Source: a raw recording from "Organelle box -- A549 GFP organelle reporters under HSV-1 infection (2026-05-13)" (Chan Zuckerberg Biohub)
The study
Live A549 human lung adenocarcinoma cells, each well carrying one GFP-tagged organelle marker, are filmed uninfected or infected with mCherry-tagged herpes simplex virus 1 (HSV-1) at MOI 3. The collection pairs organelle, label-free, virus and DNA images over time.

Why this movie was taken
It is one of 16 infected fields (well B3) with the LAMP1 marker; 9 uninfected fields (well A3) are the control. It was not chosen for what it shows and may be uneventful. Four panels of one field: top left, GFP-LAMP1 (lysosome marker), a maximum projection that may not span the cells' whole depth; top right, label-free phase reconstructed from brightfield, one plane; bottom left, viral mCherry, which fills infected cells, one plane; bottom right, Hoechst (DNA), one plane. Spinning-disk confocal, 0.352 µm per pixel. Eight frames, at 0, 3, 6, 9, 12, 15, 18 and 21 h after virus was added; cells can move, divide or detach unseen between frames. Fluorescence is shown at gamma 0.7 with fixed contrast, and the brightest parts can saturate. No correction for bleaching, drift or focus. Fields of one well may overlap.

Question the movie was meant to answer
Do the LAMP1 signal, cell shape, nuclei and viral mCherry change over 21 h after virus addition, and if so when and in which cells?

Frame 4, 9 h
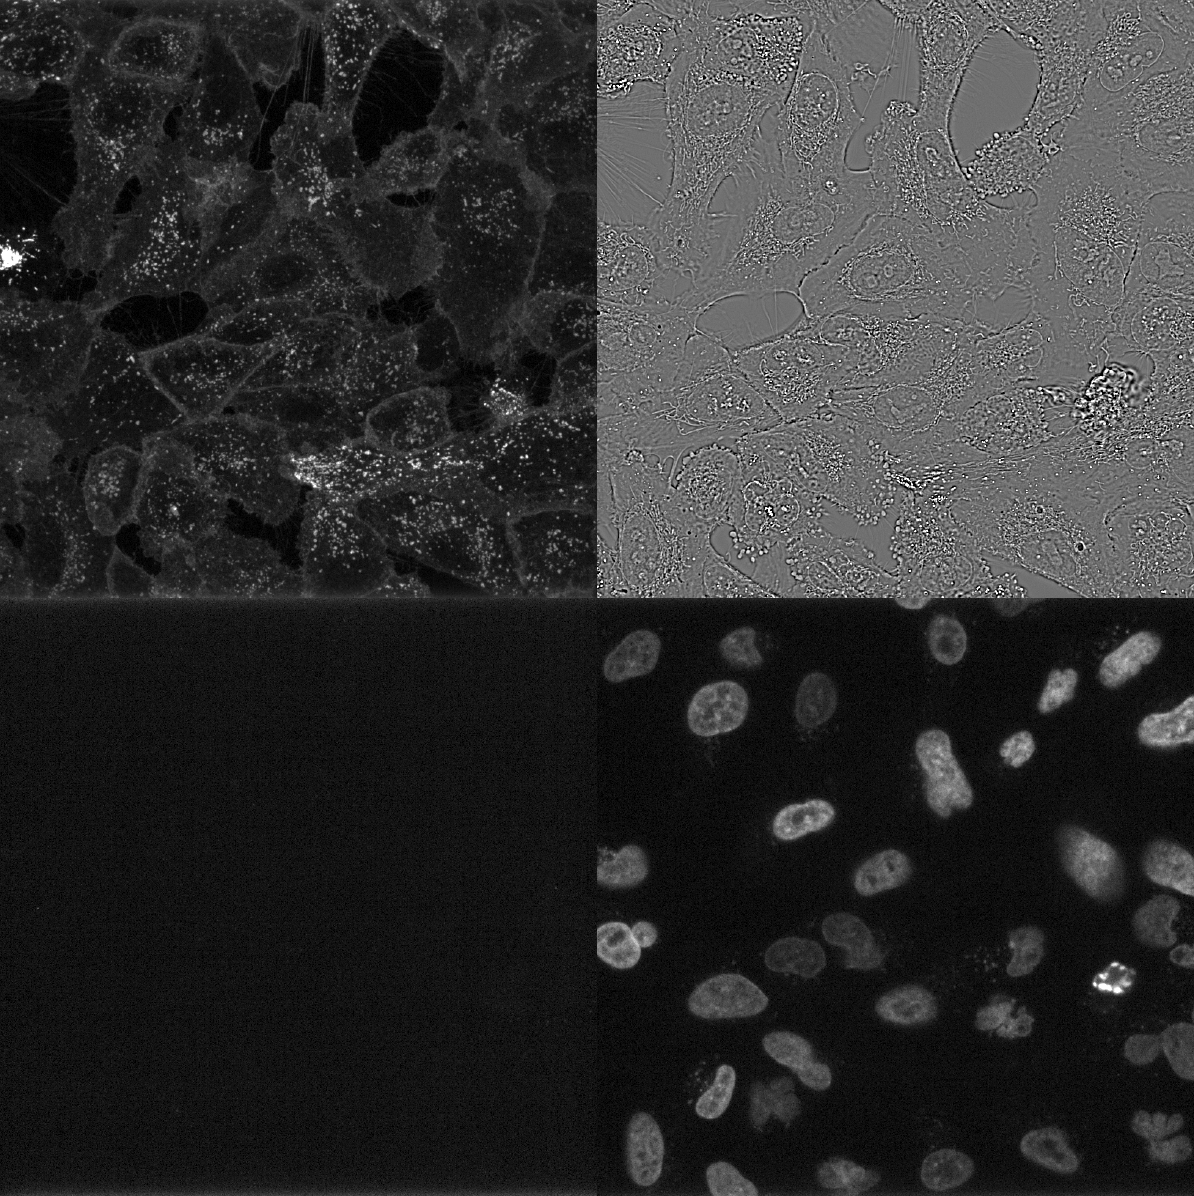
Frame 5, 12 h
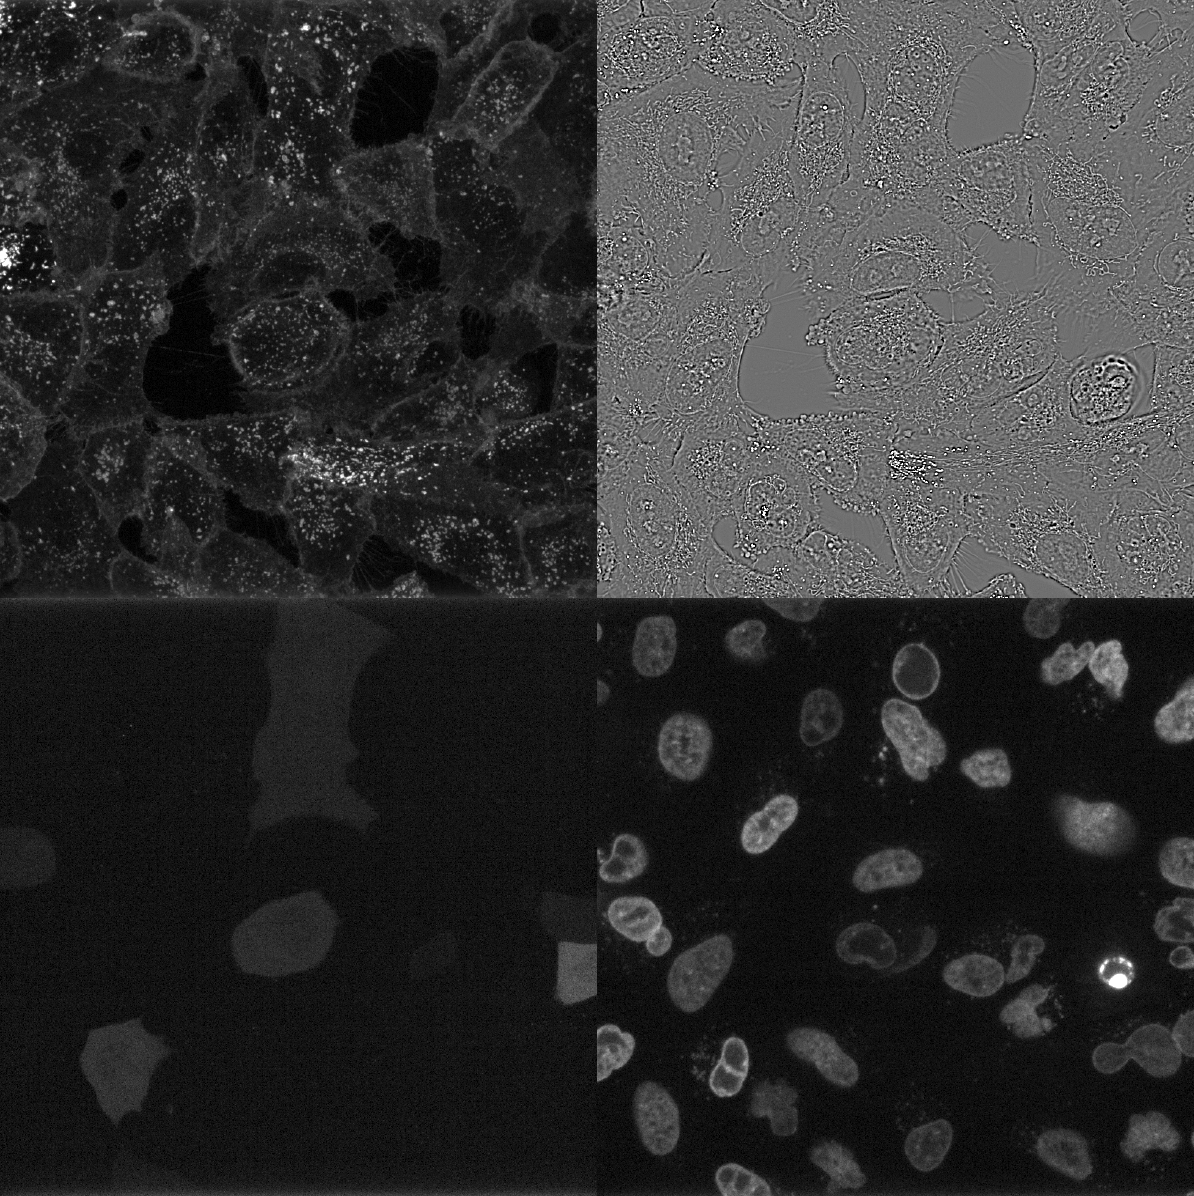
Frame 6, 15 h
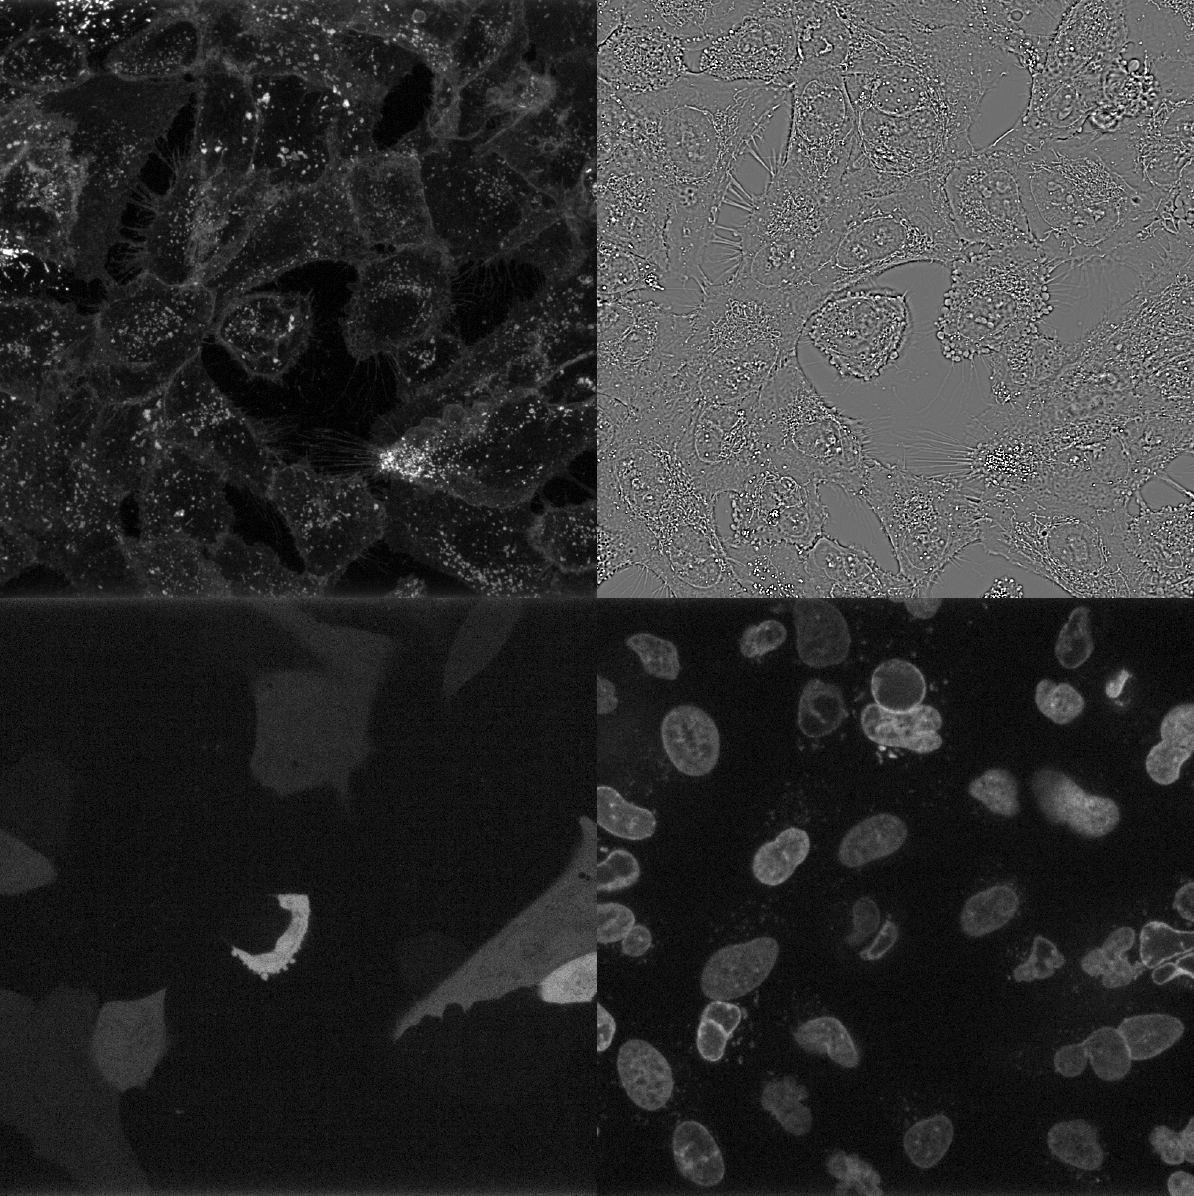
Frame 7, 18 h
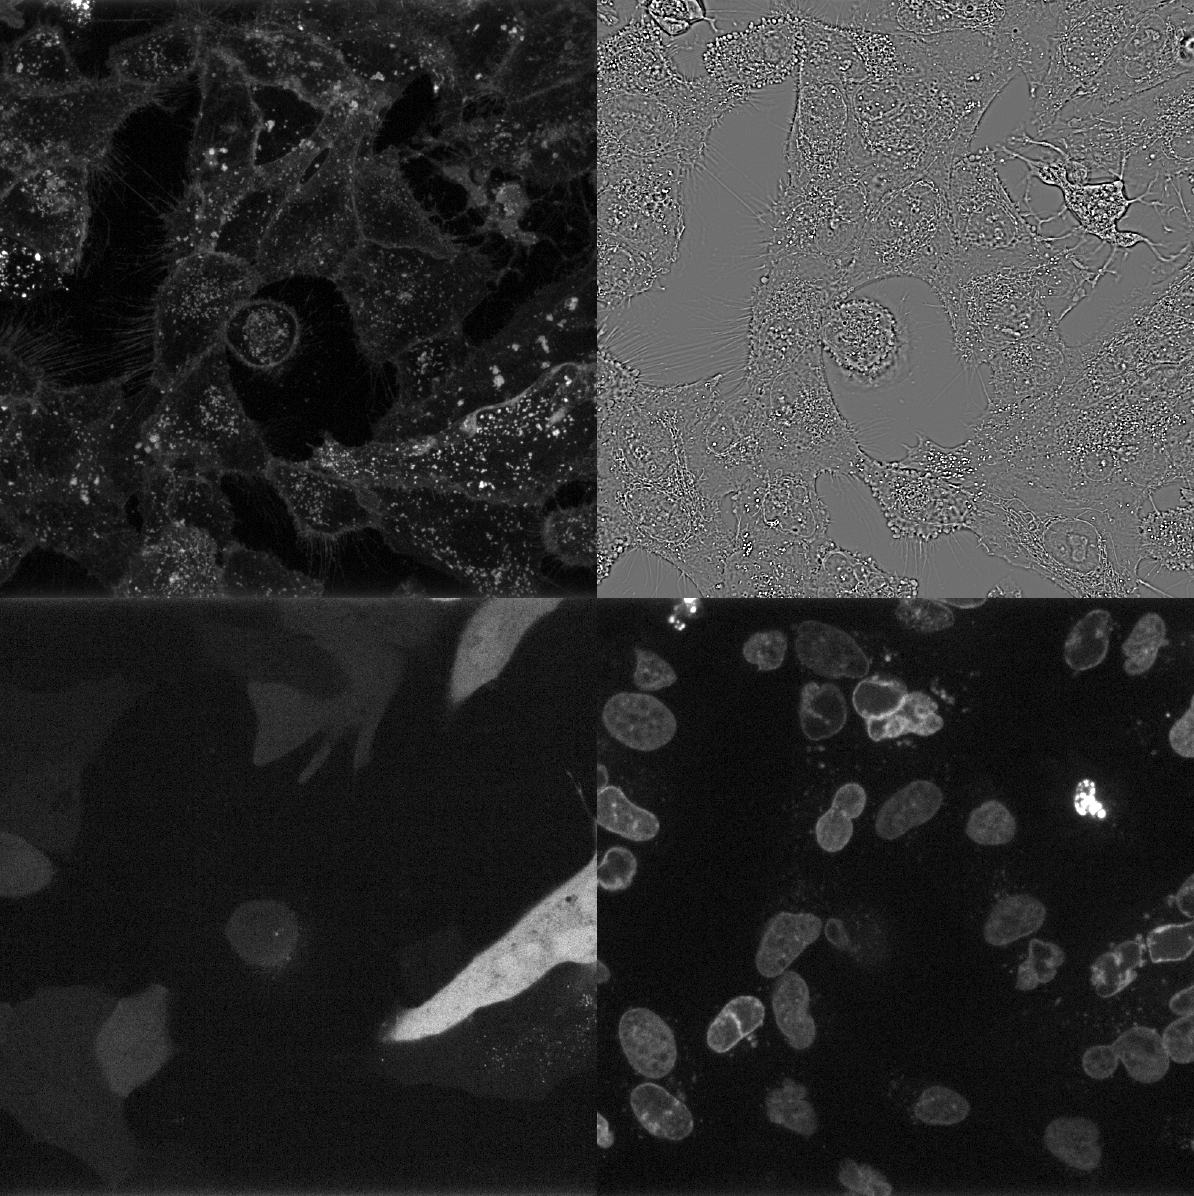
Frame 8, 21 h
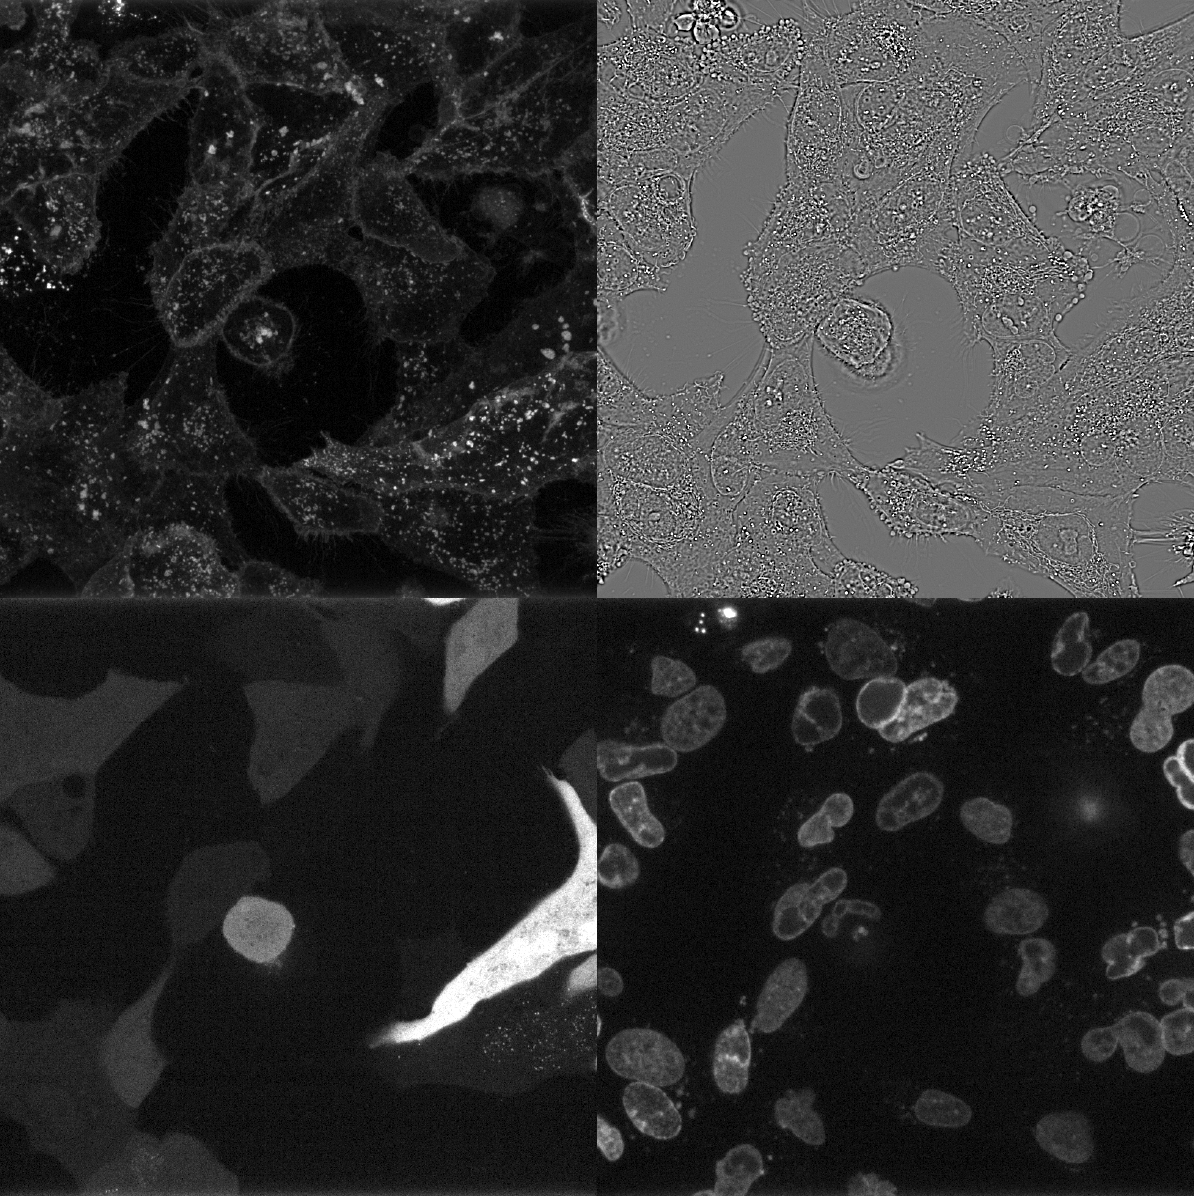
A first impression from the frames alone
A nucleus hollows progressively for 9 h in a cell with no detectable mCherry. Seen: the interior darkens and a thin rim with internal strands remains from 12 to 21 h, while this cell stays at mCherry background. Known: HSV-1 replication compartments push host chromatin to the nuclear edge, and the notes report no such nuclei in three uninfected fields. Inference: the cell may carry replicating virus that has lost, silenced or barely expresses the reporter, or its late expression may be blocked. If common, mCherry would undercount infection across the dataset.

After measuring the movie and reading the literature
A hollowed nucleus without the viral red signal
In a well given red-tagged herpes virus, one cell's nucleus slowly emptied its centre, as virus-filled nuclei do, yet showed no detectable red viral signal up to 21 hours, while 10 of 12 hollow nuclei in three fields were red whenever hollow.

The test that would settle this, staining for viral DNA or protein, cannot be run on these movies. Infection of this cell is therefore inferred, and the reason for its missing reporter is untested.

When HSV-1 replicates, its compartments fill the nucleus and press host chromatin against the envelope, so a DNA-stained nucleus looks like a ring. Of 12 hollow nuclear tracks in three infected fields, 10 were red in every hollow frame. One, the cell picked by the first reader, was never red. One in field B_3_0 was hollow and negative at 15 h and perhaps weakly red 3 h later, on an uncertain track.

The pixels bear the reader out. The nucleus is evenly stained at 3-9 h; its rim/core Hoechst ratio then rises from 0.96 to 1.18, 1.29, 1.31 and 1.38 at 12-21 h, and its hollow fraction from zero to 0.62. With red areas excluded, its mCherry exceeds the cell-free gap by 0.03-1.42 units at 12-21 h, much as at 0 h (0.99), before any reporter could appear. Hollow red nuclei read 5-231. Both channels are single planes, so projection cannot have made the ring, though a very faint signal could be missed.

Hollow nuclei were seen only in infected fields: 22 of 282 nucleus-frames at 12-21 h, against 0 of 205. But the uninfected fields are less sharply focused; matched for sharpness the comparison is 22 of 178 against 0 of 37. Frames of one nucleus are not independent, and each condition is one well.

Some measurements did not help. The nucleus grew 1.33-fold from 3 to 21 h, within the range of eight uninfected tracks (0.52-1.73). Its dimming is typical of infected fields, red or not. The LAMP1 difference of a check was contaminated by red neighbours. I keep infection at about 70%, with non-viral margination the main rival (18%).

A large undercount by mCherry is not shown: 1 of 12, or at most 2. Late or weak expression explains it at least as well as lost or silenced reporter, since a second nucleus may have hollowed before turning red.

Margination is textbook (PMC6832731; PMC7948757), and reporter gaps are known (PMC10901367; PMC5671993; PMC4234296). I did not find the pairing, a lytic ring nucleus followed for 9 h without reporter, in what I read, but it is a predictable meeting of known effects.

The deciding test is to fix at 15-21 h, stain ICP8 and a late glycoprotein in negative ring nuclei across all 16 infected and 9 control fields, and screen the stock for reporter-negative plaques.

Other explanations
1. Delayed or slow expression (sub-case of the best explanation), about 38% overall. For: of 8 hollow tracks with an earlier non-hollow frame, 6 were red at or before first hollowing and 2 hollowed first, the target and B_3_0 x 397 y 336, which may have turned red 3 h later. Against: the target stays negative through 21 h.
2. Non-viral chromatin margination (stress, early death, Hoechst or light damage), about 18%. For: PMC6832731 notes peripheral condensation in preapoptotic cells; sharp controls are few; growth is not distinctive. Against: the cell stays attached without shrinking for 9 h; 0 of 205 uninfected nucleus-frames are hollow.
3. Focus artefact, large nucleolus or vacuole, about 4%. Against: the nucleus is sharp throughout (edge 0.10-0.17) and the dark area grows over four frames.
4. mCherry present but in another plane or lost in noise, about 6%. The planes of the two channels are not documented as identical; a signal of about 1 unit would be missed.
5. Identity switch between frames, about 2%. Steps are under about 20 px and it is isolated.

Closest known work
Nearest opened: PMC6832731: Hoechst-stained Vero cells with EYFP-ICP4 HSV-1 filmed live; chromatin moves to the periphery as the compartment expands. Same: the nuclear change. Differs: cells were followed or sorted by reporter; negatives were not examined in the passages I read. Left as new: one tracked ring nucleus without reporter.
PMC7948757 (opened): dual-reporter staging; chromatin displacement cited as known; late gC-mCherry appears only in stage 3. Differs: tagged viral proteins, other cells.
PMC10901367 (opened): only 1.9-4.6% of YFP-positive Vero cells at low dose became positive for the late RFP. Same: infected cells lacking a late reporter. Differs: no nuclear form read.
PMC5671993 (opened): onset of CMV-promoter mCherry-NLS varies by more than 3 h at MOI 5, mostly 100-300 min. Differs: not out to 21 h.
PMC6570482 (opened): 45% ICP4-negative after exposure, read as abortive. Differs: no hollow nuclei in these in the passages read.
PMC4234296 (opened): KSHV GFP silencing undercounts infection. Differs: latent KSHV.
PMC5378911 (abstract only): chromatin margination and channels in HSV-1 infection.

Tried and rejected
Bleed from the red neighbour: territories end at the nucleus border.
Processing: the Hoechst and mCherry panels are single planes, so projection or averaging could not make the ring; the archive's downscaling and 3 h sampling could hide faint or brief mCherry. Gamma was undone and ratios taken within the nucleus.
LAMP1 spots (weighted size 29-46 px): withdrawn, the 55 px window includes red neighbours.
Swelling and dimming as marks of infection in this cell: rejected.
Control focus: matched for sharpness; still 0, but of 37.
More negatives: the dim pair in B_3_0 (x 515, y 315-367) only dims; the dim ring nucleus in B_3_15 (x about 490, y 215) sits in a red cell; main x 312, y 203 at 21 h is just turning faintly red (5.1). B_3_0 x 397, y 336 is out of plane at 18 h beside weakly red cells.
Looser hollow cuts give uninfected false positives: 4 of 206 at 0.15, 2 at 0.2, 1 at 0.25.
The 0 h mask of a check includes haze, so 3 h is the baseline. Automatic tracks are fragmentary; the count of 12 may contain repeats or misses.

